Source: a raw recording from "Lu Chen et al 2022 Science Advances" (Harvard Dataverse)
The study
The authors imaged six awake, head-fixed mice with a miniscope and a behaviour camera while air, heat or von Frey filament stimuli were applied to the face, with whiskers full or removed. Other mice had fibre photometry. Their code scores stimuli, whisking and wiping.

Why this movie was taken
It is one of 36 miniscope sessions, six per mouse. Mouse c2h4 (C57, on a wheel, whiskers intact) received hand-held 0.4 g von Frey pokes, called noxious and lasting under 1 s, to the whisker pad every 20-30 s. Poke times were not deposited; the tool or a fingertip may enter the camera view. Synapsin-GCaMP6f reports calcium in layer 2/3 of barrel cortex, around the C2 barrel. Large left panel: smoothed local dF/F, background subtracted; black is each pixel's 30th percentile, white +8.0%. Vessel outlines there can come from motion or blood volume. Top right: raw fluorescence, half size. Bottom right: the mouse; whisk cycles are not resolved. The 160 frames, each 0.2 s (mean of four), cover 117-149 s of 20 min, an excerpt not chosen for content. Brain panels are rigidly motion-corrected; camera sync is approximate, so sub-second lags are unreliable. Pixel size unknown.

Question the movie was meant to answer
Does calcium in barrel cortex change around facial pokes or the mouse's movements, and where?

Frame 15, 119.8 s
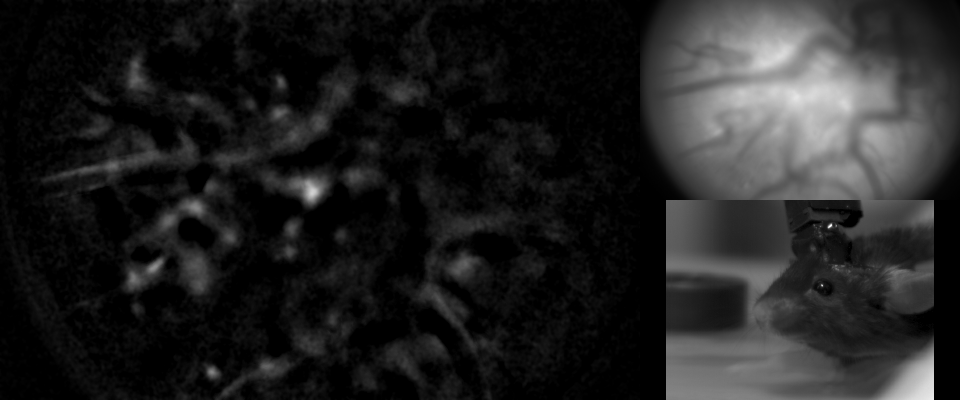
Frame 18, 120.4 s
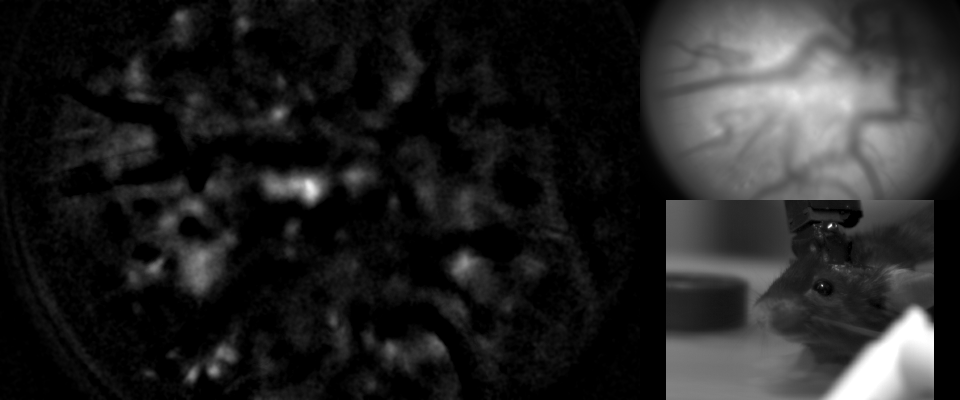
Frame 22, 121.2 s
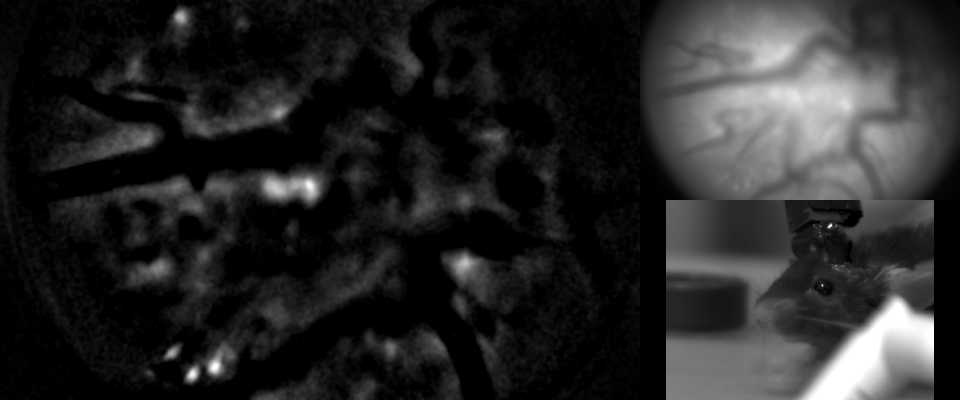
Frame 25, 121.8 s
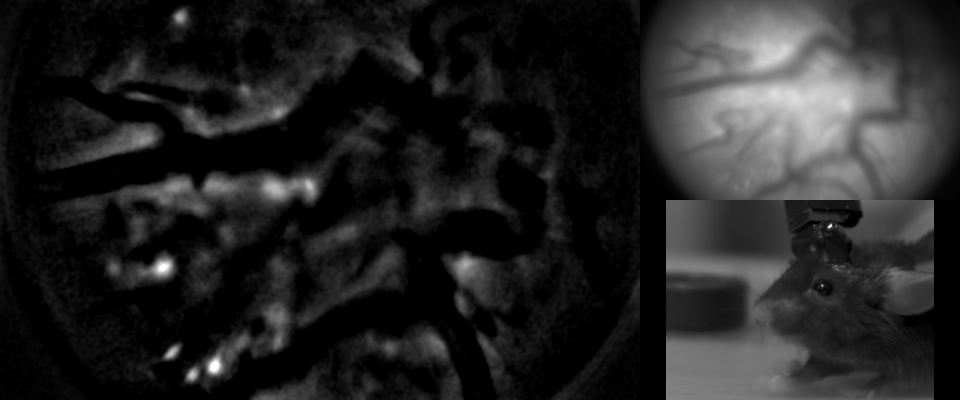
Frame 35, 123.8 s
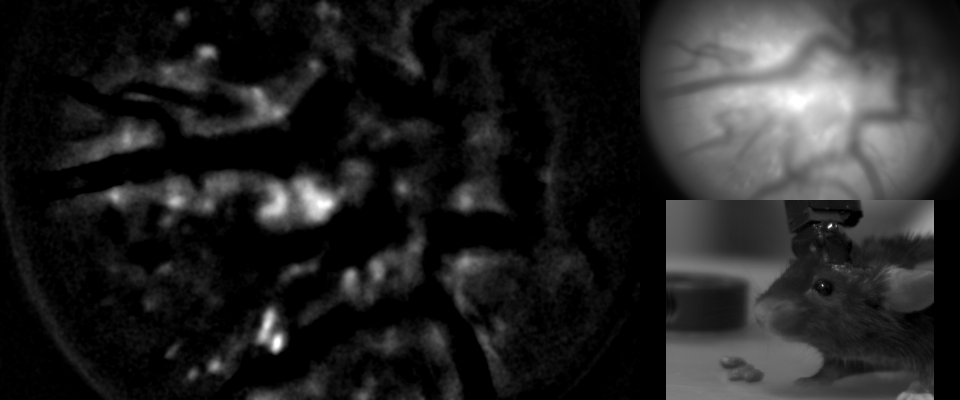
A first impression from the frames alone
Similar spatial sequence of active sites in both step-and-poke episodes, about 20 s apart. Seen: about 1-2 s after stepping starts, the central group beside the upper vessel brightens (119.8-121.4 s; same left lobe at 140.5-141.6 s). The paired spots by the lower vessel lead about 1.5-2 s after each probable poke (123.2-124.2 s; 143.4-144.4 s). About 4-5 s after each, three separate sites are bright together: the outer source of the row, a tilted source below it, and a spot on the upper vessel's wall (126.1-126.9 s; 146.2-147.0 s). The notes describe these as separate turnover and do not link the episodes. Inference: this could be a reproducible order of recruitment through touch, stepping and recovery, or a repeated blood-volume and focus cycle that reveals the same tissue in the same order. The soft patch at 146 s has no clear counterpart at 126 s, so the repeat is partial.

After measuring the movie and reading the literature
A few spots repeat their delays after pokes
After two face pokes 20 s apart, 13 of 101 spots away from vessels in mouse barrel cortex brightened again at nearly the same delay, more than chance, but most active spots differed, blood vessels followed the same schedule, and in another session of this mouse 8 of those 13 spots stayed dark.

The first reader's broad sequence is not supported, but a smaller repeat is real. Mouse c2h4 was stepping when a filament reached its whisker pad at about 120 s and again at about 141 s. Each time it swept a paw past the face, stepped on and then stopped.

Thirteen of 101 off-vessel sources weakly tied to the vessels have peaks about 20.5 s apart, against 4.8 with shuffled identities (p about 0.001), and no other scanned lag gives this. In raw fluorescence the paired spots peak 1.1-1.9 s after tool withdrawal both times, the outer row at 4.1 and 3.9 s, and the vessel-wall spot at 4.9 s twice, with 7-13% changes against noise of 0.3-0.5%.

The test most needed to call this neuronal came out against it. Removing two vessel components abolishes the excess (4 vs 3.5), while planted repeats survive. On-vessel sources also recur (9 vs 2), and vessel frames match best at 20.1 s. In favour of calcium, the pair and outer row stay quiet during this movie's other vessel cycles. Cells at vessel walls could also leak into the vessel components; that is inference.

The wider order fails. The central tip and right lobe are strong only in episode 1. The left lobe peaks with the pair, then before it. The tilted site is late, then already up with the pair, and it and the wall spot also fire at 131 s without a poke. Sources active in both episodes number 67 of 180, no more than the 74 expected. Without the named sites, off-vessel order is absent (rho 0.01), although a planted order is recovered at about 0.9.

In the whisker-trimmed session of the same field, 8 of the 13 repeating sources were silent after the first poke, and only three could be ordered, so order was not testable there. That session has its own recurrence excess (10 vs 3.2), which survives vessel regression but not thinning (p=0.07). Four movies from three other mice show none that is clear.

I infer sparse activity tied to phases of two similar bouts, overlaid on a vascular cycle. Which event drives it is untested. Mixed running and touch cells in barrel cortex are known (PMC6565743), as are vascular changes in a calcium-insensitive label (PMC12119086). The source paper could not be opened. All pokes, matched unpoked runs and a calcium-insensitive control are needed.

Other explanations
1. Blood-volume or focus cycle revealing the same tissue in the same order: about 25%. For: vessel PC1 holds 53% of vessel variance and the pattern repeats at 20.1 s; on-vessel points at +4-5 s drive much of the all-source correlation; regressed test null with a working positive control; the wall spot rises just as the vessel recovers. Against: the pair and outer row ignore other vessel cycles, and the wall spot also fires at 131 s.

2. Reproducible poke-evoked recruitment order: about 10%. For: rho 0.64-0.83 in bright off-vessel sources active in both pokes (n=8-14); lag-specific recurrence. Against: rho 0.01 without named sites; central and tilted sites break order; 8 of 13 repeaters silent in c2h4_vf_no.

3. Chance plus selection of matching spots: about 5% as the whole story. Against: 13 vs 4.8, only at the poke lag. It may explain most of the broad sequence.

Processing. Clipping at the 30th percentile is not the cause (raw panel agrees); saturation is 0.02% of pixels; no duplicate-level frame match. Smoothing and background subtraction can shape spots next to dilating vessels, rigid correction leaves focus and deformation, and 0.2 s averaging is too fine to create a 20 s lag. The excerpt holds only two pokes, so a chance resemblance of the two bouts cannot be excluded.

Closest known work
Nearest opened: PMC6565743 (passages read). Two-photon imaging of mouse barrel cortex while running with and without whisker touch: L2/3 activity rises with running, and touch, run, integrative and rest cells coexist. Same: sparse mixed movement and touch responses, which would give different cells at different phases of a bout. Differs: no noxious poke and no cell order across bouts in the passages read. Left as new: only the within-movie recurrence of delays over seconds around two pokes, 13 of 101 sources.

PMC12119086 (passages read): GFP changes by about 1% at locomotion onset and relates to vessel cross-section, differently from cell to cell. Same: the vascular rival. Differs: mainly two-photon, V1 and ACC, smaller than 7-13%.

PMC9243138 (passages read): barrel and dysgranular S1 responses to touch and noxious stimuli including a 10 g von Frey. Differs: the von Frey data are electrophysiology; no order over seconds in the passages read.

PMC10212951 (abstract only): reproducible response sequences in monkey visual cortex; different area and species.

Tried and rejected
- Frame similarity as evidence of order: the 20 s match is two blocks, not a line, and vessels give a stronger one.
- All-source rank order: inflated by on-vessel points.
- Circular-shift null: replaced by identity shuffling, which keeps the population rate.
- Positive controls: planted order with 1 s jitter gives rho 0.86-0.92; planted repeats survive vessel regression.
- My first draft said the order changes in c2h4_vf_no. Withdrawn: only 3 of 13 repeaters had usable peaks (rho -0.5, p=0.67). What is shown is that most were silent.
- c2h4_vf_no: poke 1 with later stepping activated 43 of 129 joint sources, poke 2 with little movement 13; n=2, so only a hint that movement matters.

